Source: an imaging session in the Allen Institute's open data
# A motor cortex cell that earned water without a single detectable burst

For 42 minutes, the fluorescence of one cell in a mouse's motor cortex pulled a water spout toward the mouse's tongue. The cell succeeded on 204 of 208 trials. It kept succeeding while the experimenter raised the signal needed almost 16-fold, and it finished 26% brighter than it began. By the scorecard, this is a brain learning to control one of its own neurons.

The cell itself tells a different story. It produced no detectable calcium burst, and it was no brighter during trials than between them. It glowed steadily, first near the threshold and later well above it, and the spout crept forward on that glow. The 24 cells recorded beside it were just as free of large bursts. Their light carried three other things: a mechanical slide of the brain during licking, a delayed dimming that looks like the shadow of dilating blood vessels, and a slow wandering that was largely private to each cell. The session says little about spiking, and a good deal about the living tissue in which spiking is measured.

## The circuit and the experiment

Layer 2/3 of motor cortex is a recurrent network whose activity changes as animals learn. A brain-computer interface poses it a sharp problem: reward depends on one "conditioned" cell, and the circuit must discover which. In earlier work with this task, mice improved within tens of trials. The conditioned neuron increased its activity more than its neighbours did, and its brief bursts delivered most of the spout's travel in the last second before reward (Daie and colleagues, 2026, bioRxiv preprint).

Here, 25 hand-picked spots, presumed to be cells, were imaged by two-photon microscopy 120 µm deep in primary motor cortex, around the top of layer 2/3, at 58 frames per second. Each includes any light from surrounding tissue. The animal was a water-restricted female, 24 weeks old. She carried the gene-editing enzyme Cas9, but the records name no targeted gene, no cell type and no fluorescent indicator, and they list only a detector for red light. Brightness therefore cannot be assumed to mean firing. Her previous training is also unknown.

Three minutes of rest were recorded before the task. Each trial then began with a tone, and the spout advanced over 7 mm at a speed proportional to the conditioned cell's brightness above a fixed threshold. If it arrived within 10 seconds, a lick released water. After a three-second pause, the signal had to stay low for 0.2 seconds before another trial could start. "Low" was a separate level, which rose with difficulty from 3% to 45% above the threshold.

The mouse was engaged. She collected 201 rewards, and although successful trials lasted from under one second to over nine, her first lick landed within half a second of the spout's arrival on 78% of the trials in which she licked.

## 1. The cells showed no large calcium transients

A neuron carrying a typical calcium indicator is dim most of the time and flares when it fires a burst. These cells did not behave that way. Their few large upward swings came almost entirely around licking, and downward swings were at least as common. Once fluctuations shared across the field were set aside, none of the 25 produced a calcium-shaped event of 40% or more in 45 minutes of rest and task. The conditioned cell produced none reaching 25%. Artificial events of 50% added to the same traces were recovered 87% of the time, so large bursts in individual cells would have been seen.

A few cells had a slight excess of small upward blips, and single spikes could easily hide in the noise, which was 10 to 16% per frame. The result does not show that the cortex was silent. More probably the label reported spikes weakly or not at all. The usual calcium indicators glow green, so a red detector may have been watching an activity-independent marker. A slower sensor, a calcium indicator saturated or swamped by background light, or cells that fire continuously could also look flat. These possibilities cannot be separated here.

## 2. A steady glow moved the spout

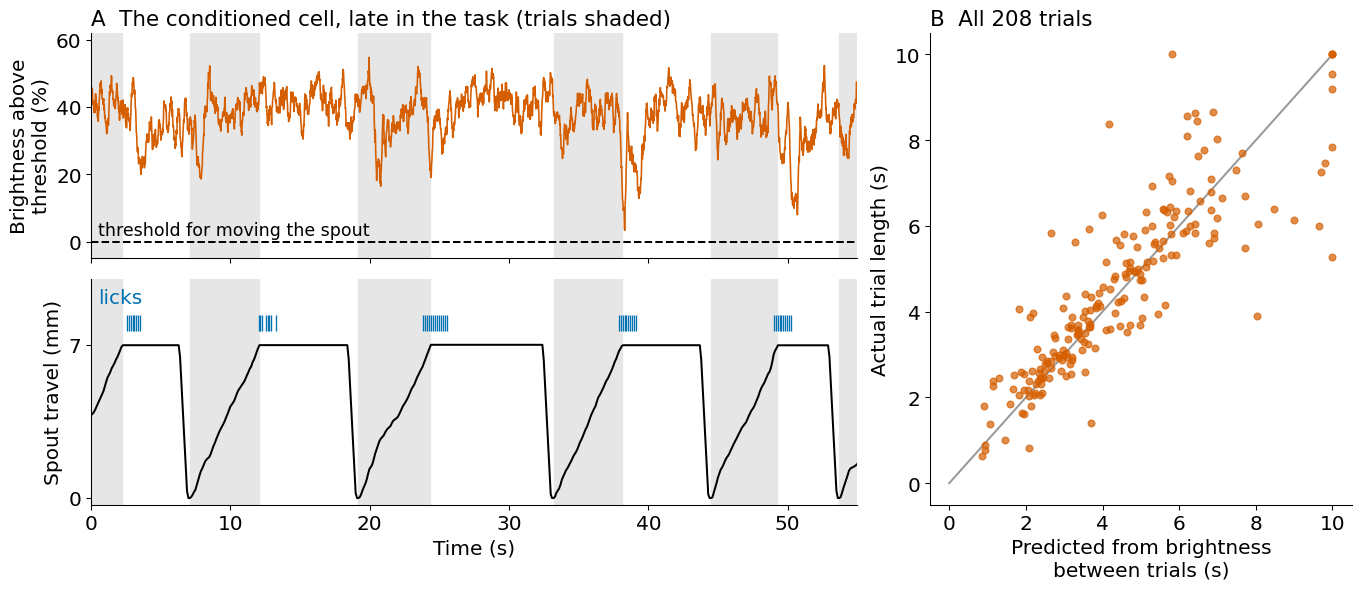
The threshold lay inside the conditioned cell's resting range: with no task running, the cell exceeded it on 67% of frames. For the first six and a half minutes of the task it hovered at threshold, and frame-to-frame noise poking above that line supplied about 70% of the drive to the spout. In the last nine minutes it exceeded threshold on 98% of frames, and the spout advanced in smooth ramps (panel A). The final second of a typical trial supplied 25% of its travel, against 24% expected at constant speed. The closing burst of the earlier study was absent.

Nor did the cell answer the tone: its change over the next second and a half was −0.6%, with a standard error of 0.3%. Away from licking, it was about 2% dimmer during trials than while waiting for them. Part of that deficit is built in, because bright spells delayed the start of trials, but no trial-locked rise emerged in any quarter of the session.

Its brightness between trials, together with the difficulty setting, predicted how long each trial would take (correlation 0.86, panel B). Imaginary trials begun at random moments within half a minute of the real ones would have succeeded 98% of the time, the same as the real trials, with the same median length of 4.1 seconds. The mechanism is simple accumulation. The interface adds up any excess over threshold, so a constant offset serves as well as a well-timed burst.

## 3. The conditioned cell brightened, but so did others

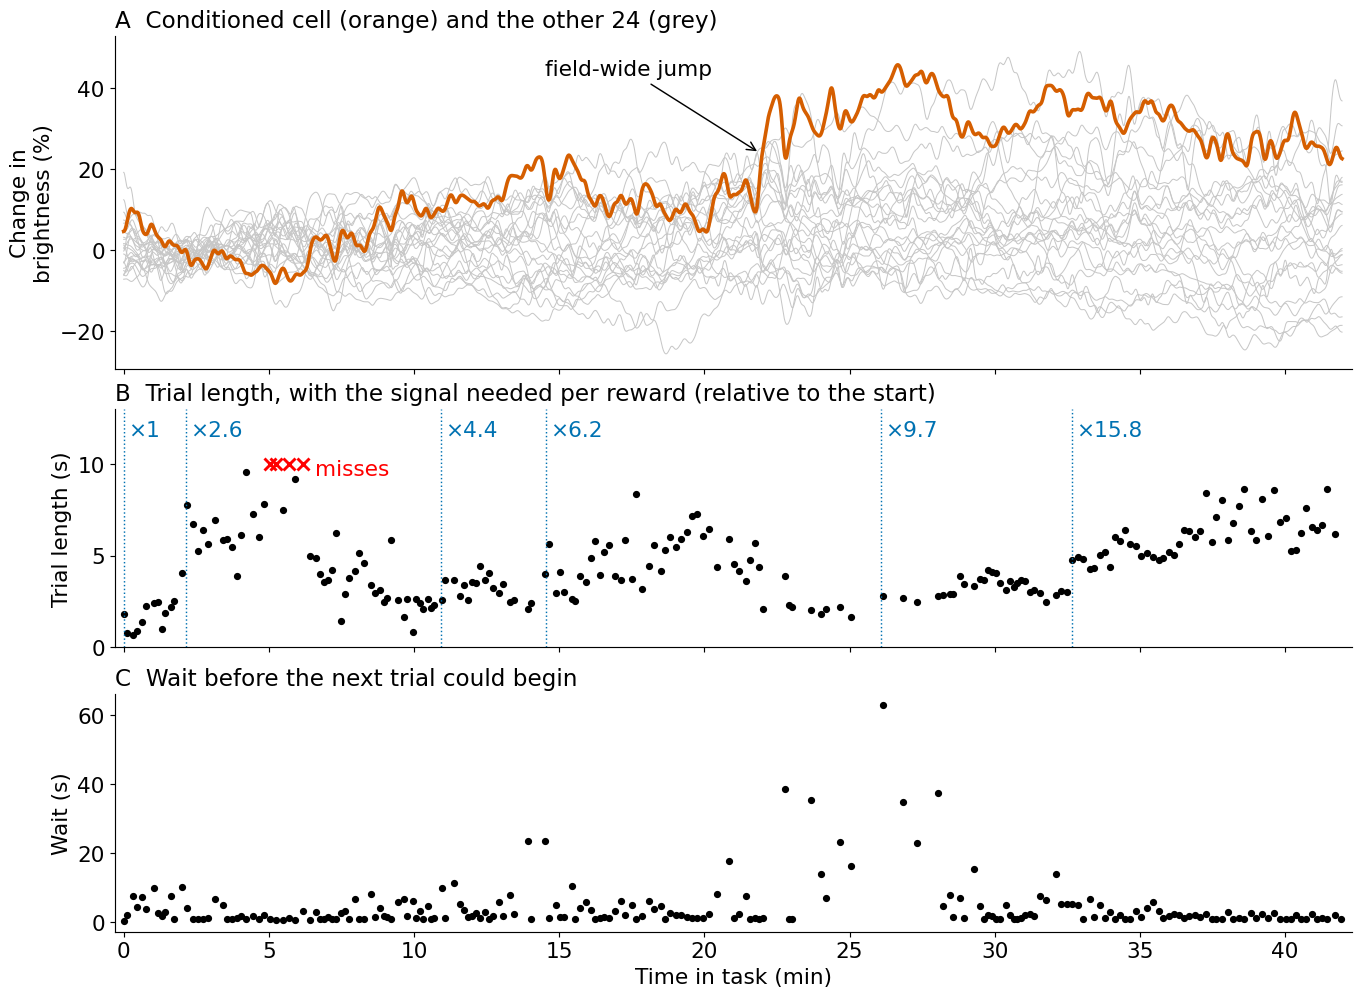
The cell's slow brightening was essential to the score. The signal required for a reward rose in five steps to 15.8 times its starting value (panel B), equivalent to raising the steady glow needed from 1% to 18% above threshold. Yet the last 174 trials were all hits. Had the cell stayed as it was in the first five minutes, it would have succeeded on about 43% of all trials and on none at the final difficulty.

One stretch looks like learning. After the first increase in difficulty, the cell sagged and produced the session's only four misses, between five and six and a half minutes in. Over the next few minutes it brightened by 16%. At unchanged difficulty, trials shortened from a median of 6.4 seconds for the first five to 2.3 seconds for the last five. But much of the rise was recovery from the sag, another cell rose about as much over the same interval, and six of the other 24 did so at some point. A sustained, reward-driven change in the cell's state is possible but not needed to explain it.

Nor was the cell singled out across the whole session. Its 26% gain from the first five minutes to the last five was matched by four cells that controlled nothing and gained 23 to 27%. Others lost as much as 20%, and the median cell gained 4%.

Its sharpest rise was partly shared. Near minute 22 it jumped by 17% within seconds (panel A). At the same moment, six other cells brightened by more than 5% and six dimmed by more than 5%, the largest abrupt field-wide change of the session. A small shift of the focal plane would do this, bringing some cells into focus and taking others out, and the microscope's noisy estimate of depth did move by about 3 µm. Changing focus is the likeliest source of the jump, though perhaps not of all of it: no other cell changed by more than 11%, and the others' changes predicted only about a third of the conditioned cell's.

## 4. At its brightest, the cell earned the least

The jump had a perverse result. A brighter cell finishes trials faster, and the median trial fell from 5.3 seconds in the six minutes before to 2.2 seconds in the six minutes after. But a steadily bright cell rarely becomes dim enough to let the next trial begin. The median wait grew from 1.9 to 23 seconds, and once reached 63 seconds (panel C above). Income fell from 5.1 to 2.0 rewards per minute, with no misses at all.

Even these waits did not end because the cell went quiet. The interface often froze briefly on one reading, and a freeze on a single dim frame could pass for 0.2 seconds of low signal. None of the 13 waits in this stretch ended with the cell itself staying low that long. Across the session, about three quarters of waits ended on such a freeze.

The task is designed for a neuron that can switch between firing and silence. This cell stayed bright for about six minutes while brightness was costing the mouse most of her water. Normal pacing returned only after the cell had faded somewhat and the experimenter had made the task harder, which also relaxed the standard for a low signal. The mouse showed no sign of lowering the signal at will, although no cue told her to and she had rarely needed to before.

## 5. Licking slid the brain and gave cells false reward responses

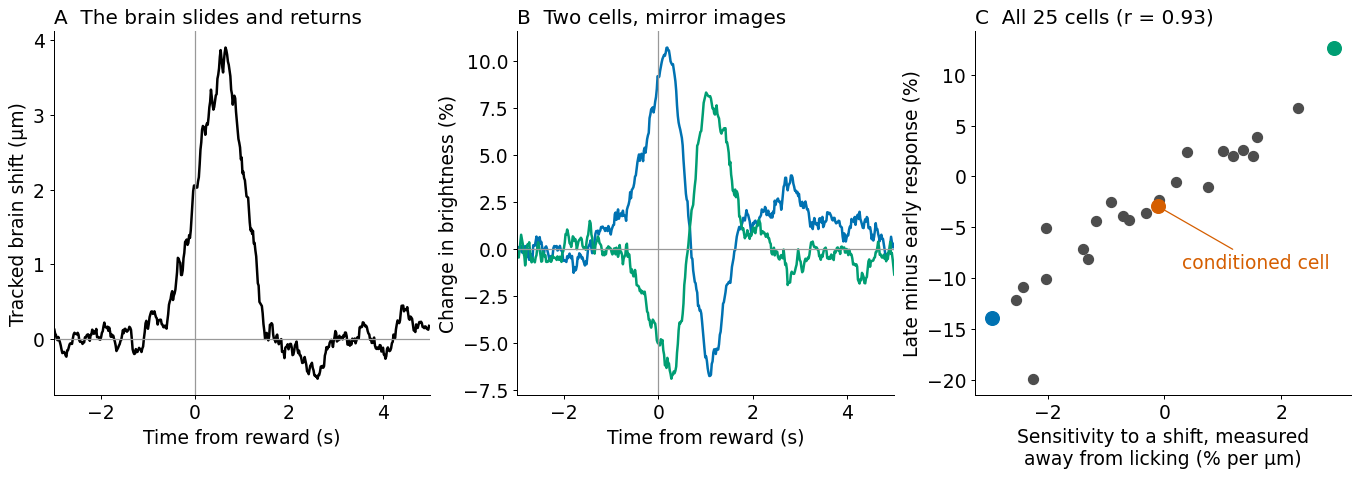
All 25 cells changed brightness around reward, beyond what randomly shifted reward times produced. In the first half second, 11 brightened and 8 dimmed. About a second after reward, 4 were brighter and 14 dimmer. Many swung one way and then the other, some in near-perfect opposition (panel B). The pattern resembles two ensembles that inhibit each other.

Its main cause was mechanical. As the mouse licked, the brain slid sideways by roughly 4 µm and returned within about two seconds (panel A), while its estimated depth shifted by about 2 µm. The microscope followed the tissue by moving each cell's measuring outline, but only twice a second. The outlines therefore lagged on the way out and again on the way back. A cell sitting off-centre in its outline would brighten during one lag and dim during the other, and a cell off-centre in the opposite direction would do the reverse.

Each repositioning of the outlines changed a cell's brightness within a single frame, which revealed how sensitive that cell was to displacement. The most sensitive changed by about 3% per micrometre. This sensitivity, measured at least two seconds away from any lick, predicted the direction and size of the cells' swings at reward with a correlation of 0.93 (panel C). On held-out stretches, tracked motion explained 27% of the median cell's second-to-second variance. Licks, rewards and tones together added only 3 percentage points.

The conditioned cell was almost indifferent to the direction of this slide, and it dimmed when the mouse licked. Licking offered her no shortcut to moving the spout.

## 6. A delayed dimming followed licking, with or without water

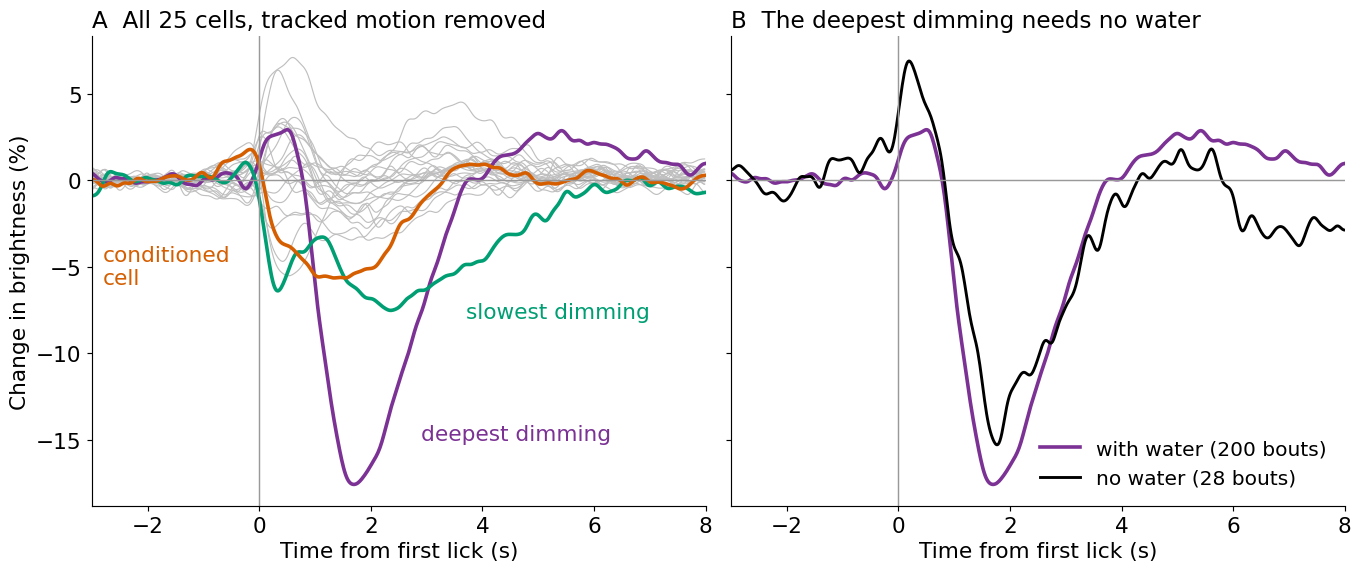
One response outlasted the slide and survived the removal of tracked motion. About two seconds after licking began, 11 of the 25 cells were reliably dimmer, while 5 were brighter by 2% or less. The dimming was very uneven (panel A). The median cell lost under 1%, and a slow cell lost 7.5% at 2.4 seconds. The conditioned cell lost up to 6%, but half of that came within a quarter of a second, which suggests leftover movement. One cell lost 18%. It reached half depth at 1.1 seconds, bottomed out at 1.7 seconds, had half recovered by 2.8 seconds, and overshot by 3% at around five seconds. It dimmed on 94% of rewarded licking bouts.

Water was unnecessary. In 28 isolated bouts of licking that brought no reward, the same cell dimmed by 15% with the same timing (panel B), even though the brain slid less than half as far. The pattern across cells was nearly the same with and without water (correlation 0.96, or 0.88 without the deepest cell). Six dips of 13 to 17% also appeared in that cell during the rest period.

The dip behaved like a stereotyped pulse set off by the start of movement. Bouts lasting 1.1 seconds produced a 19% dip. Bouts lasting 2.4 seconds produced a 16% dip, which recovered only about half a second later.

The probable mechanism is vascular. Active cortex dilates its arterioles, with timing that varies from one vascular branch to another (Rungta and colleagues, 2021, Communications Biology). Blood absorbs light, and cortical neurons filled with an activity-independent green protein show behaviour-linked changes that can rival those of real activity sensors (Yogesh and colleagues, 2025, eLife). A cell lying beneath a responsive arteriole should dim about a second after movement starts, recover within a few seconds, and differ sharply from cells under clearer tissue. This cell fits that description. No vessel was measured, however, so the explanation remains an inference. Inhibition of a continuously active cell, or a slow movement in depth, could contribute.

Together, the slide and the dimming made licking easy to read from the cells. On a scale where 0.5 is chance and 1 is perfect, a typical single cell distinguished licking from not licking at 0.69 on held-out data, allowing for delayed signals. Five cells reached 0.82, ten reached 0.89 and all 25 reached 0.95. The deeply dimming cell alone reached 0.92, and the brain's position, with no cells at all, reached 0.89. Removing tracked motion left the full population at 0.95, but it also left the dimming and some fast swings at the first lick (panel A). An excellent readout of behaviour from motor cortex here gives no assurance of a motor code.

## 7. Each cell wandered largely on its own over minutes

The slowest signal is the hardest to explain away. Apart from its overall trend, the typical cell's brightness wandered with a standard deviation of 4.9%, about nine times what frame noise would produce on this timescale. The wandering had no single rhythm or duration: a cell typically changed by about 5% over one minute and 8% over eight. One cell brightened by 18% in under a minute during rest.

The cells mostly wandered separately. The average correlation between pairs was 0.12, although individual pairs ranged from −0.7 to 0.7. Tracked brain position predicted essentially none of the typical cell's wandering, and adding all 24 other cells predicted only about 28% of it on held-out stretches. Changes in laser power or general arousal should have been more widely shared. Drifting focus, which affects each cell differently, is harder to exclude.

The task did not seem to drive it. Over equal three-minute spans, the wandering measured 2.7% at rest and 2.6% during the task, and no cell followed the reward rate convincingly.

One guess is that the label reports a slow internal state of each cell. Such states exist: a few seconds of activity in noradrenaline-releasing axons can activate protein kinase A in individual cortical neurons for minutes (Nomura and colleagues, 2020, iScience). Nothing here identifies that pathway, though. Slow changes in steady firing, in nearby capillaries or in the local shape of the tissue would also fit. Whatever its source, wandering of this size was enough to matter. For a cell sitting near threshold, a few percent separated quick rewards from misses.

## What the session shows

In this one mouse, on this one day, near-perfect performance came from a cell with no detectable bursts and no rise during trials. Its resting brightness determined both how fast rewards came and when they stalled. Brain motion demonstrably shaped the fast reward responses of its neighbours. Blood flow probably shaped the slower ones, and the origin of the minutes-long wandering is open.

None of this contradicts the evidence that motor cortex can learn to drive a single neuron. It shows that rising brightness, shortening trials, opposed reward responses and accurate decoding can all appear together without establishing such learning. Whatever this cell's spikes were doing, its light lacked timing: it did not rise when the trial called for it.

